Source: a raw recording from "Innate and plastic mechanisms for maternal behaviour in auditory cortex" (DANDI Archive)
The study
The authors image calcium in excitatory or inhibitory neurons of the auditory cortex of female mice while playing tones, recorded pup distress calls, or calls morphed to be faster or slower. They ask how much of the cortex's sensitivity to pup calls is innate, and how experience with pups and oxytocin shape it.

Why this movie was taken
It is one of many recordings comparing mice before and after co-housing with a mother and litter. Mouse NV60 (C57BL/6) is here a pup-naive virgin female at baseline; she was later co-housed while slowed calls were played. Two-photon imaging in vivo, one grey panel: a calcium indicator (not named) in excitatory neurons, brighter as calcium rises with firing. Calls with changed intervals between syllables were played, but sound times are not stored, so no brightening can be tied to a sound. Raw frames 233-466 of 820, about 3.9 per second; the clip runs 0 to 58.62 s. A 5-frame running mean (1.3 s) and slight smoothing blur brief events; fine flickering grain is photon noise. Contrast is fixed; motion and bleaching are not corrected. Scale not recorded; the picture may be rotated or mirrored.

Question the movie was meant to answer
How do excitatory neurons in a pup-naive female's auditory cortex behave while pup calls of altered tempo are played?

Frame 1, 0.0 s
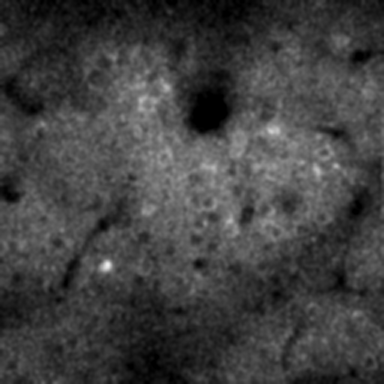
The excitatory neurons of this pup-naive female's auditory cortex sit in a dense mesh of their own and their neighbours' dendrites and axons. That neuropil gives the diffuse, hazy glow. Several somata appear as rings with dark centres, because the indicator fills the cytoplasm and is largely kept out of the nucleus. Blood vessels carry no indicator and absorb light, so a large vessel, probably running vertically, leaves a round void, while thinner branches and capillaries leave dark streaks. Some small dark discs are probably unlabelled cells or weakly expressing neurons.

When a neuron fires, calcium enters through voltage-gated channels, then is pumped out, so its soma brightens quickly and fades over about a second. In other work, auditory cortex typically answers sound sparsely, with few cells responding to any one call. The experiment asks whether this untrained circuit already responds to pup calls of altered tempo.

At this moment most somata barely exceed the neuropil, consistent with low firing. One compact cell beside a long thin vessel is much brighter, and a few others, including one near the large vessel, are moderately bright. A single frame cannot separate recent spiking from high resting calcium or heavy indicator expression; later dimming would favour activity.

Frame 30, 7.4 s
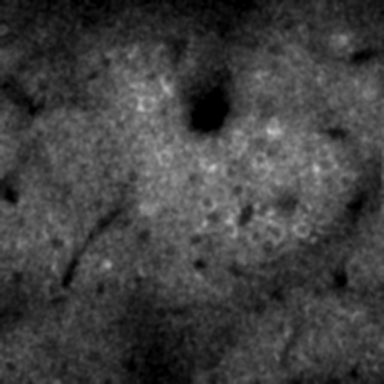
Individual excitatory neurons fire in brief, scattered bouts while most of their neighbours stay quiet. The bright cell beside the thin vessel loses most of its excess signal within about 2.6 s and then stays only slightly above the neuropil. This favours clearance of calcium after a burst over heavy indicator expression.

Two other cells then become active together. A soma below and to one side of the large vessel and a compact, oval cell farther from that vessel begin to brighten by 2.6 s and peak at about 3.1–3.6 s. The soma is back near baseline by 4.9 s, while the oval cell declines more slowly, perhaps after a longer spike train. Their overlap could reflect shared input, from a call or from spontaneous cortical activity, or chance. The tissue also shifts slightly near 2 s, just before they rise. On the other side of the large vessel, a tiny spot, probably a dendrite in cross-section or a bouton, then lights up alone at about 5–6 s and fades by 7 s.

The cell nearer the large vessel stays bright throughout, so high resting calcium or strong expression is more likely there. By 7.4 s a few ring-shaped somata stand out more, but slight tissue movement in depth could explain this as well as firing.

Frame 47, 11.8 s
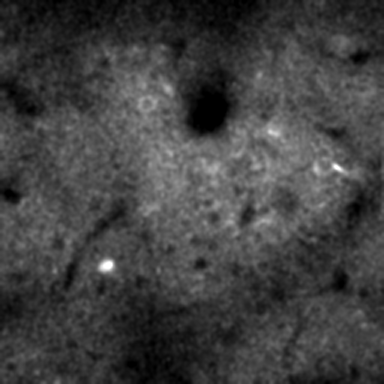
The compact neuron beside the thin vessel fires again. It stays modestly above the neuropil through 11.0 s and is several-fold brighter by 11.8 s, while most neurons around it stay quiet. This second rise after the earlier decay strengthens the case for bursts of spikes driving calcium entry, rather than steadily strong expression.

At nearly the same time, a short, thin process lights up beside a ring-shaped soma on the far side of the large vessel. Its elongated shape suggests a stretch of dendrite, perhaps filled with calcium by back-propagating spikes or local synaptic input, though nothing shows that it belongs to the adjacent soma. The two rises could reflect a shared call, spontaneous activity or coincidence.

Many ring-shaped somata near the centre lose their crisp outlines together by 11.8 s. A small shift of the tissue in depth explains this better than falling activity, and may have helped bring the process into view.

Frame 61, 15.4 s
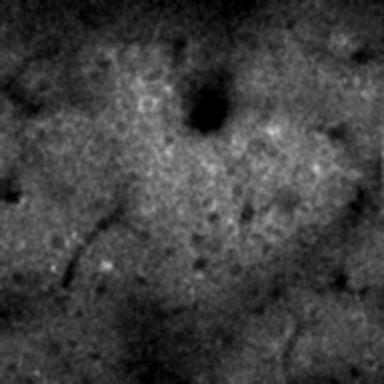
The compact neuron beside the thin vessel completes a second calcium transient. Its signal peaks around 12.3–13.1 s, remains strong at 13.6 s, then falls steeply to a modest level by 14.8 s. The broad peak suggests a train of spikes, with calcium clearance taking over once firing slows, although frame averaging and a slow indicator would also broaden it.

The dendrite-like process across the large vessel recovers sooner, fading by 13.6 s. Thin processes often clear calcium quickly because they have much membrane for their volume, but a shorter input or a slip out of focus could also explain this. The adjacent ring-shaped soma shows no matching large rise, so shared identity remains unsupported.

A tiny spot in the neuropil lights up at 13.1 s and is gone by 14.8 s, probably a dendrite in cross-section or a bouton. By 15.4 s a side branch of the thin vessel and several somata look clearer, so a depth shift is likelier than widespread firing.

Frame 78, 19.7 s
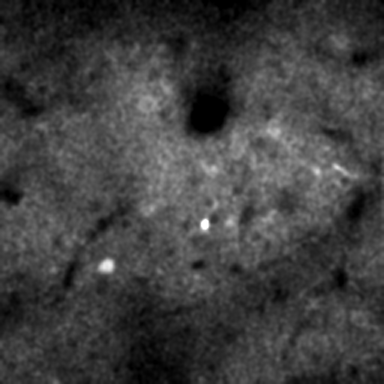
The circuit produces another brief cluster of calcium rises while most somata stay quiet. The compact neuron beside the thin vessel first makes a small transient, roughly doubling its low signal at about 17.5 s and losing the gain by 18.9 s, as a few spikes would produce. A compact structure in the central neuropil, only a faint speck at 17.4–18.2 s, becomes intensely bright by 18.9 s and larger by 19.7 s. Nearby rings are still sharp at 18.9 s, so calcium entry from a strong burst explains its onset better than a focus shift. It is smaller than the ring-shaped somata, so it may be a thick dendrite cut across or the edge of a soma.

The compact neuron then brightens strongly by 19.7 s, and the dendrite-like process across the large vessel lights up with it, as at 11.8 s. This repeat makes shared input, from a call or from spontaneous or movement-related activity, more plausible. The tissue shifts at 19.5–20 s and many rings blur, so displacement could exaggerate the process's rise. It is a poor explanation for the compact neuron, however, because a shift of similar size near 2 s left that cell dim.

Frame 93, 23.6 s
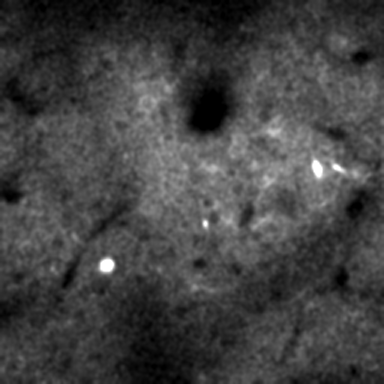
The compact neuron beside the thin vessel and the dendrite-like process across the large vessel become active together for a third time. Both peak near 20.5 s and then recover: the process sinks almost into the neuropil by 22.3 s, and the neuron dims until 23.0 s. Both are strongly bright again at 23.6 s. The tissue shifts slightly at 23.0–23.8 s, as it did before the two earlier joint rises. Body movement or arousal may therefore accompany this shared activity, although a call cannot be excluded as the trigger.

The oval structure just beside the process, probably the compact cell that fired at about 3 s, surges with them within about 0.6 s. It had risen only slightly with the process at 19.7–20.5 s. The two may be branches of one neuron crossing the plane, though no link is visible, and the oval structure fired alone the first time.

The central compact structure does not join in. It shrinks and dims gradually over about 4 s, probably clearing a large calcium load or firing on at a declining rate, so the co-activation is selective.

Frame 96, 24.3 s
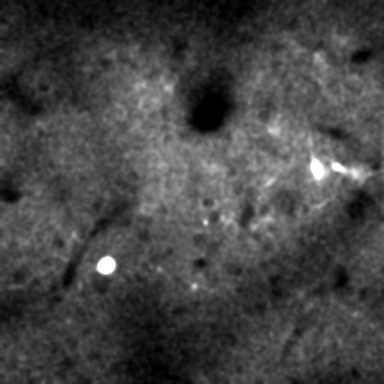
The calcium rise spreads into many fine processes and the surrounding neuropil, mostly on the side of the large vessel where the paired structures lie. There the neuropil itself brightens by about 11% by 24.1–24.3 s, while the neuropil beyond the thin vessel barely changes. About ten small neurites and spots, near the pair and elsewhere, light up over the same second. Neuropil calcium sums axons and dendrites of many neurons [PMC5519560], so a local wave of input is the likeliest cause. Small dark discs probably stand out because the neuropil around them is brighter, although a slight tissue shift near 23–24 s may expose some neurites.

Within the pair, the broader, oval structure swells in the image and tapers into a faint, thin neurite. This makes it more likely a small soma or a thick dendritic trunk than a thin branch. The narrower one brightens along its length into a patch farther from the large vessel, from which a fine branch continues. Back-propagating spikes could fill such connected dendrites, but a dark gap still separates the two structures, so one shared neuron remains a guess.

The compact neuron beside the thin vessel stays intensely bright and looks slightly larger, probably because its dimmer edges now saturate. The central structure keeps fading, so not every active site joins.

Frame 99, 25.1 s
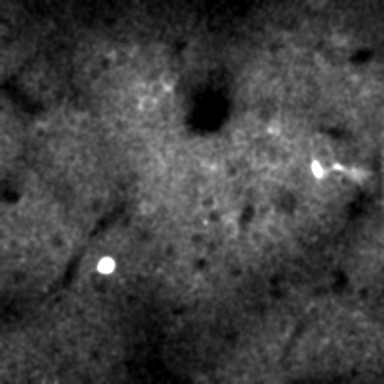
The local wave of activity subsides and the paired structures begin to recover, while the compact neuron beside the thin vessel still holds a high calcium load. The oval structure stays intensely bright but narrows, and its thin neurite fades steadily from 24.6 s. The narrower structure and its outer patch dim over the same period, and the fine branch beyond the patch is gone by 24.8 s. Firing has probably slowed so that extrusion overtakes entry, with thin branches clearing first.

Two other short processes nearby and a small spot in the lower neuropil fade at the same time. The neuropil around the pair also loses its gain, falling from about 11% above its usual level to almost none by 25.1 s. Because that drop is confined largely to the side where the neuropil had brightened, shared recovery explains it better than movement alone. As the haze falls, ring-shaped somata on the opposite side of the large vessel sharpen, though a small depth shift may add to this. The compact neuron shrinks only modestly, and its saturated centre could hide an earlier decline, so I cannot tell whether it is still firing.

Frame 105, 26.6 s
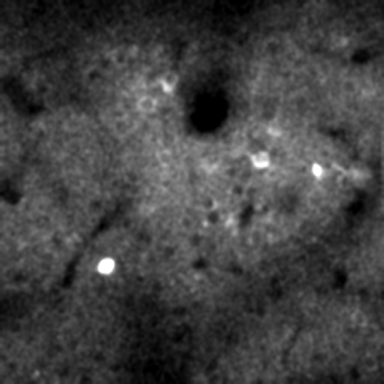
An excitatory neuron that had been quiet for over 20 s becomes active as the paired structures recover. The soma between the large vessel and that pair, the cell that fired at about 3.3 s, is barely distinguishable at 25.1 s, appears faintly at 25.6 s and brightens steadily through 26.6 s. Its bright, cup-shaped cytoplasm surrounds a dimmer centre, probably the indicator-poor nucleus, and a short neurite stub emerges from one corner. Calcium entry during a spike train is the best explanation, because nearby rings change far less than a depth shift should produce. Frame averaging makes the climb look more gradual. At 3 s it fired with the oval structure, whereas now it lags that structure by about 2 s, so any shared input is loose.

The narrower paired structure loses most of its signal by 25.6–25.9 s, leaving a thin process. The oval one shrinks over the same time but then holds a bright core, so it clears more slowly or still fires. The compact neuron by the thin vessel remains saturated at its centre, though its bright area shrinks until about 26.1 s and then partly regrows, so its load fluctuates.

A cell bordering the large vessel also brightens from 26.1 s, but rings beside it sharpen too, so movement may contribute there. Activity is staggered across cells, which does not suggest one synchronous population response.

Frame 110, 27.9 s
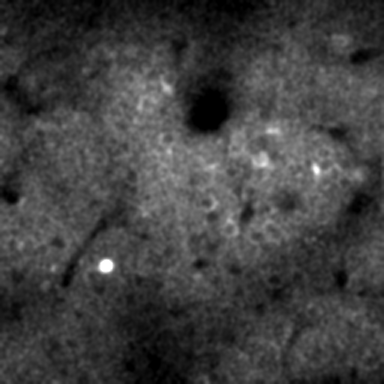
The cup-shaped soma between the large vessel and the paired structures finishes its brief calcium transient. It holds its peak until about 27.4 s, dims step by step from 27.6 s, and is only moderately above the neuropil by 27.9 s. Its firing has probably slowed or stopped, so pumps and exchangers now remove calcium faster than it enters.

The oval paired structure also narrows and loses brightness, resuming the recovery that had paused earlier. The compact neuron by the thin vessel is still saturated, but its bright area, steady to 27.4 s, now shrinks again, so its load is falling.

The bright cell on the opposite side of the large vessel peaks at 27.1 s and fades over the next second, probably ending a transient of its own at nearly the same time. A depth shift may add to these declines, since several dim ring-shaped somata below the cup-shaped cell become distinct together while a ring near the bright cell blurs. The newly clear rings look like resting cells coming into focus rather than a new wave of firing.

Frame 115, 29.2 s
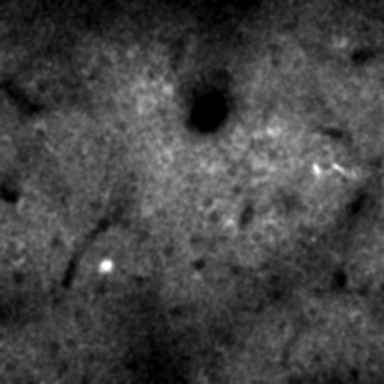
The paired structures across the large vessel become active again. The oval one dims until about 28.7 s, then rebrightens by 29.2 s. The narrower process starts to rise at 28.9 s and climbs sharply at 29.2 s, probably as new spikes or synaptic input reload it with calcium. The compact neuron beside the thin vessel keeps shrinking until 28.9 s and then stops, without a clear rise yet. Its long decay could mask the start of a response, so its absence from the event cannot be claimed.

The neuropil around the pair is also about 8% brighter by 29.2 s, which points to input reaching many processes at once. That haze probably makes rings look blurred, because the vessels and dark discs show no displacement beyond the usual frame-to-frame variation. Added calcium therefore explains the process's surge better than a depth shift.

A faint, thin line now bridges much of the gap between the paired structures, which favours branches of one neuron, although the edge of a ring-shaped soma beside it could mimic a link.

The cup-shaped soma sinks nearly into the neuropil by 28.7 s, ending its transient.

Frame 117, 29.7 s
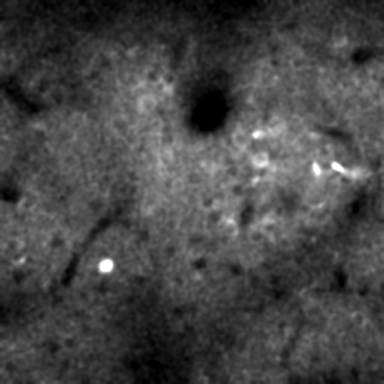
The event grows into the broadest activation so far. The neuropil on the pair's side of the large vessel climbs to about 14% above its usual level by 29.7 s, and the neuropil beyond the thin vessel to about 7%. Since neuropil calcium pools axons and dendrites of many neurons [PMC5519560], a wave of shared input or a change of brain state is likely. The vessels and dark discs keep their usual pattern, so the tissue has not clearly moved.

The compact neuron beside the thin vessel joins in, reversing its decay by 29.4 s and becoming larger and saturated again at 29.7 s. This is its fourth joint rise with the narrower process. The paired structures swell by 29.4 s, and the outer patch keeps brightening. The faint bridge between them does not brighten in step, so it adds little support for one shared neuron.

More sites between the large vessel and the pair are recruited. A small spot, perhaps a dendrite or the edge of a soma, lights up by 29.4 s, and the earlier cup-shaped soma rises abruptly by 29.7 s. Other short neurites brighten in the same second, including one beyond the thin vessel. A patch beside the spot fades, so a small local shift may contribute there. Most somata still show no clear rise of their own.

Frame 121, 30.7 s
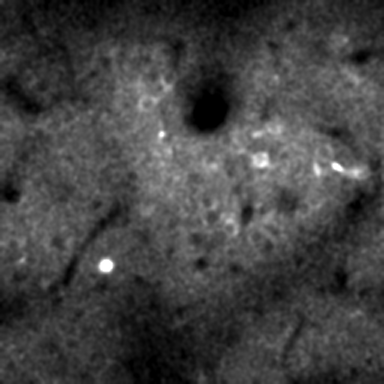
The small recruited group now comes apart, with each structure holding or losing its calcium on its own schedule. The ring-shaped soma between the large vessel and the pair brightens until about 30.2 s and stays bright at 30.7 s while the ring above the oval structure sharpens, so spiking explains it better than a focus change. Its dim centre partly fills, probably because the plane grazes cytoplasm above or below the nucleus.

The oval paired structure dims from 30.2 s and is only moderately bright by 30.7 s, while the narrower process keeps a bright core and its outer patch persists. Around 26 s the narrower process faded first, so fixed differences in clearance cannot explain the order. Separate inputs or depth could.

The spot beside the ring-shaped soma also fades by 30.7 s, and a new one appears across the large vessel at 30.5 s. Rings sharpen near both, so movement may contribute. The compact neuron stays saturated.

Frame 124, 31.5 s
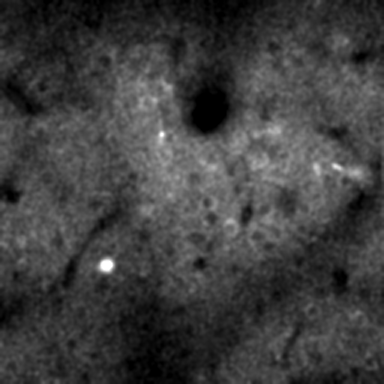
The ring-shaped soma between the large vessel and the paired structures ends its second short calcium transient. It is clearly dimmer by 31.0 s, and by 31.5 s only a faint patch rises above the neuropil. As after its first transient, firing has probably stopped or slowed, leaving pumps and exchangers to clear the calcium.

The narrower paired process now also shrinks to a thin, moderately bright core, with most of its loss after 31.0 s, while its outer patch and the oval structure fade more gently. The compact neuron beside the thin vessel stays saturated, so its load outlasts the others', though saturation hides whether it still fires.

Tissue movement probably steepens these declines: the ring above the oval structure and the rings beside the large vessel blur by 31.5 s, while dark discs near the centre clear. The small spot across the large vessel dims only partly and shows a faint, thin extension, so it is probably part of a neurite.

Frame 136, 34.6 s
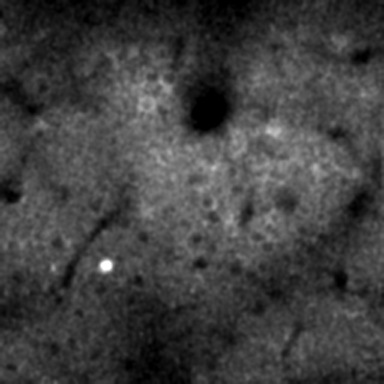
The compact neuron beside the thin vessel takes on another calcium load and then begins to clear it. Its saturated area expands by 32.0 s, stays near its largest until about 33.0 s, then shrinks steadily to 34.6 s. A renewed spike train is likely, with extrusion winning once firing slows.

This time the paired structures show no clear joint surge. The narrower process holds its bright core until 32.5 s, then loses most of it by 33.0 s, while the neuron is still near its peak. The oval structure lingers as a weak spot, and by 34.6 s both nearly match the neuropil. Any coupling between these sites and the compact neuron is therefore intermittent, as a varying common input could produce.

The small spot across the large vessel fades by 32.0 s. By 34.6 s, a ring-shaped soma beside that vessel and many small dark discs are sharper, so a depth shift may contribute to these losses. Most somata stay quiet.

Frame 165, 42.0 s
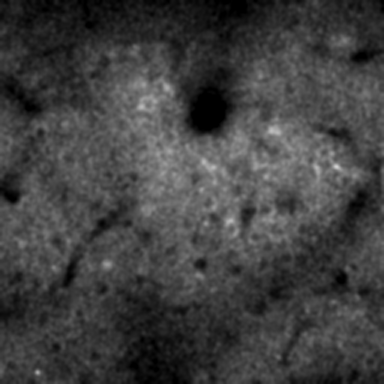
The compact neuron beside the thin vessel lets its calcium fall, reloads once more, and only then ends its long bout. Its signal sinks from about 35 s to roughly half its earlier displayed level by 36.9 s, jumps back to saturation by 37.4–38.1 s, loses most of this by 39.4 s, and then fades slowly to a faint spot by 42.0 s. The last fall shows that this cell can clear calcium within about 1–2 s, so the high signal from 23.6 to about 36 s probably needed repeated spiking rather than slow extrusion alone. A focus shift is unlikely to explain the final loss, because the thin vessel and nearby dark discs remain recognisable.

The oval structure, the narrower process and its outer patch brighten modestly with this reload, at about 36.9–38 s, and fade by 39.4 s. This is a fifth, weaker joint rise. The tissue shifts at 36.9–37.6 s, again with the onset, so movement or arousal may accompany the input, and displacement may exaggerate the faint processes. Fine neurites stand out once more at 42.0 s with the compact neuron recovered, but too weakly to separate calcium from focus. A ring-shaped soma in the central neuropil and a thin oblique neurite also become clearer, but only modestly, so tissue movement may reveal them. Most somata stay quiet.

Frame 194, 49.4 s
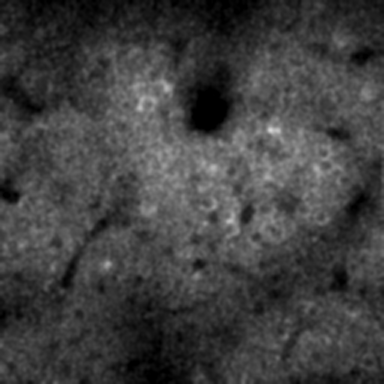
The recorded excitatory neurons enter a quiet stretch of about 7 s, broken by one modest somatic transient. A soma beyond the thin vessel's upper end, hardly visible before, brightens at 43.0 s, peaks near 44 s and is nearly back in the neuropil by 46 s, less than half as strong as the cup-shaped soma's transients. The vessels hold still at its onset, so a few spikes are the likeliest cause. The compact neuron stays a faint spot, varying only slightly, so its long bout of firing has probably ended. The bright cell near the large vessel remains bright, which fits high resting calcium or strong expression better than bursts.

The fine neurites near the earlier paired structures give way to ring-shaped somata by 43.3 s, reappear weakly at about 47 s, and give way to rings again by 48.1 s. This exchange suggests that the tissue is moving between two depths, although movement alone does not account for the much brighter earlier surges.

By 49.4 s, several rings are crisp but barely above the neuropil, as expected of resting cells in focus. If calls played here, they drove no obvious large response in these cells.

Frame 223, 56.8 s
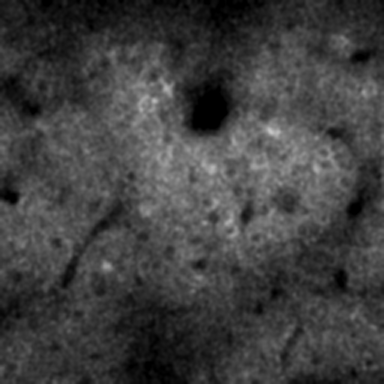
The compact neuron beside the thin vessel produces one small calcium transient, while the surrounding excitatory neurons stay largely quiet. Its signal dips at 50.7 s, climbs by 52.0 s, peaks near 53.0 s and is clearly lower by 54.3 s, ending close to its starting level at 56.8 s. A short burst of a few spikes is the likeliest cause, far weaker than the firing that kept it saturated earlier. The cell has therefore left its sustained bout but probably still fires occasionally.

The rise coincides with the tissue's largest displacement so far, at 51.7–52.5 s. A shift of similar size near 2 s left this cell fading, and the signal still climbs once the tissue has settled at 53.0 s, so displacement alone is an unlikely cause. The animal's movement or arousal could instead have gone with the firing. The paired structures do not surge with it: only a short bright streak shows among the rings there at 53.2 s, which I would not count as renewed joint activity. A cell bordering the large vessel, modestly brighter at 49–51 s, drops abruptly as the tissue shifts, so its change cannot be read as calcium. No population-wide response to a call is apparent.

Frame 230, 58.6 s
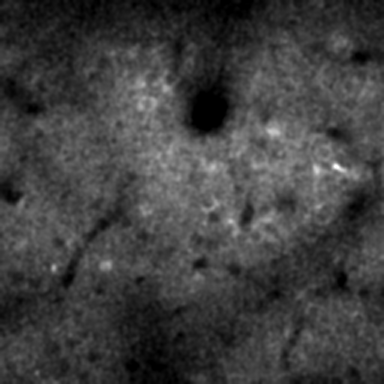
The narrower process of the earlier pair across the large vessel probably takes on a fresh calcium load as the recording ends, while the compact neuron beside the thin vessel stays near its modest baseline. The process is absent at 57.3 s, bright by 57.9 s and still bright at 58.6 s, with a faint extension toward its outer patch. A short neurite near the pair brightens weakly with it, as it did in the earlier strong surges. The oval structure rises only modestly.

Tissue movement may help expose them: nearby rings soften by 57.3 s, before the process appears, and the thin vessel's outline changes. However, a similar exchange near 47 s revealed only weak neurites, so added calcium, from back-propagating spikes or local synaptic input, is likely. With the compact neuron showing no clear rise, any coupling between these sites is again loose.

A tiny spot across the thin vessel from that neuron, which has come and gone since the first seconds, brightens again by 58.1 s; it is perhaps a dendrite or bouton drifting through the plane. Most somata stay quiet, so activity remains sparse to the end, and none of it can be tied to a call.

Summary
Excitatory neurons report firing here through calcium, which enters during spikes and is then pumped out. In this pup-naive female, activity is sparse: most ring-shaped somata barely exceed the neuropil throughout. The compact neuron beside the thin vessel is bright at 0 s, recovers by about 2.6 s, fires again near 12–14 s and weakly near 17.5 s. From 19.7 s it enters a long bout, with dips near 23.0 and 36.9 s, that ends after a last reload at 37–38 s. The paired structures across the large vessel, probably dendrites or a small soma, act partly together. The narrower surges near 12, 20, 23.6 and 29.2 s, weakly near 37 s and again from 57.6 s; the oval one fires near 3, 23.6 and 29.7 s. A cup-shaped soma nearby shows three transients, near 3.3, 27 and 30 s. Around 24 s and, more widely, 30 s, many small processes and the neuropil itself brighten. A quiet stretch from about 40 s is broken by a modest transient in another soma at 43–46 s and a small one in the compact neuron at 53 s. Tissue movement exaggerates or mimics some changes.

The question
The movie answers this only partly. During a session of altered-tempo calls, a few excitatory neurons or processes fire strongly and irregularly while most somata stay quiet. The frames at 23.6 and 27.9 s show that selectivity, and those at 34.6 and 58.6 s show activity dropping out or returning in single structures. Two broader events do occur: neuropil near the paired structures rises by about 11% at 24 s and 16% at 30 s, the second reaching about 8% beyond the thin vessel. They could be call responses, spontaneous activity or arousal. The sound times are missing, so the movie cannot show whether any cell responds to calls, prefers a tempo or ignores sound. Averaging and noise could also hide weak responses. One baseline recording says nothing about innateness, experience or oxytocin.

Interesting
1. The compact neuron keeps high calcium for much of 19.7–38.4 s, then clears it within 1–2 s. This could mean persistent firing or repeated bursts; its dips and reloads favour bursts. I am fairly confident it is activity. It lacks a dark nucleus, however, so it could be a dendrite in cross-section or a cell with indicator in its nucleus, a known sign of indicator toxicity [PMC9699699]. Targeted electrical recording and a depth stack would test this.

2. The compact neuron and the narrower process rise together near 11.8, 19.7, 23.6, 29.4 and 37 s, but not at 57.9 s. Their signals correlate at 0.64, and at 0.62 in another baseline recording of the same field, more than for any time-shifted comparison tested. Intermittent shared input is therefore likely. The oval structure followed the compact neuron in this movie but not clearly in the other. Correlation across the full recordings, with sound times, would help.

3. Five of the compact neuron's six steepest rises (11.8, 20.0, 23.6, 37.4 and 52.2 s) coincide with tissue displacement, but that at 29.7 s does not, and shifts near 2 and 8.7 s bring no rise in it. In the other baseline recording this link was not significant for the compact neuron. Body twitches linked to arousal can modulate auditory cortex neurons [PMC13326863], and depth shifts can change the brightness of small structures [PMC7318612], so movement could go with firing or merely expose processes. Tracking movement and pupil with a calcium-independent label would separate these.

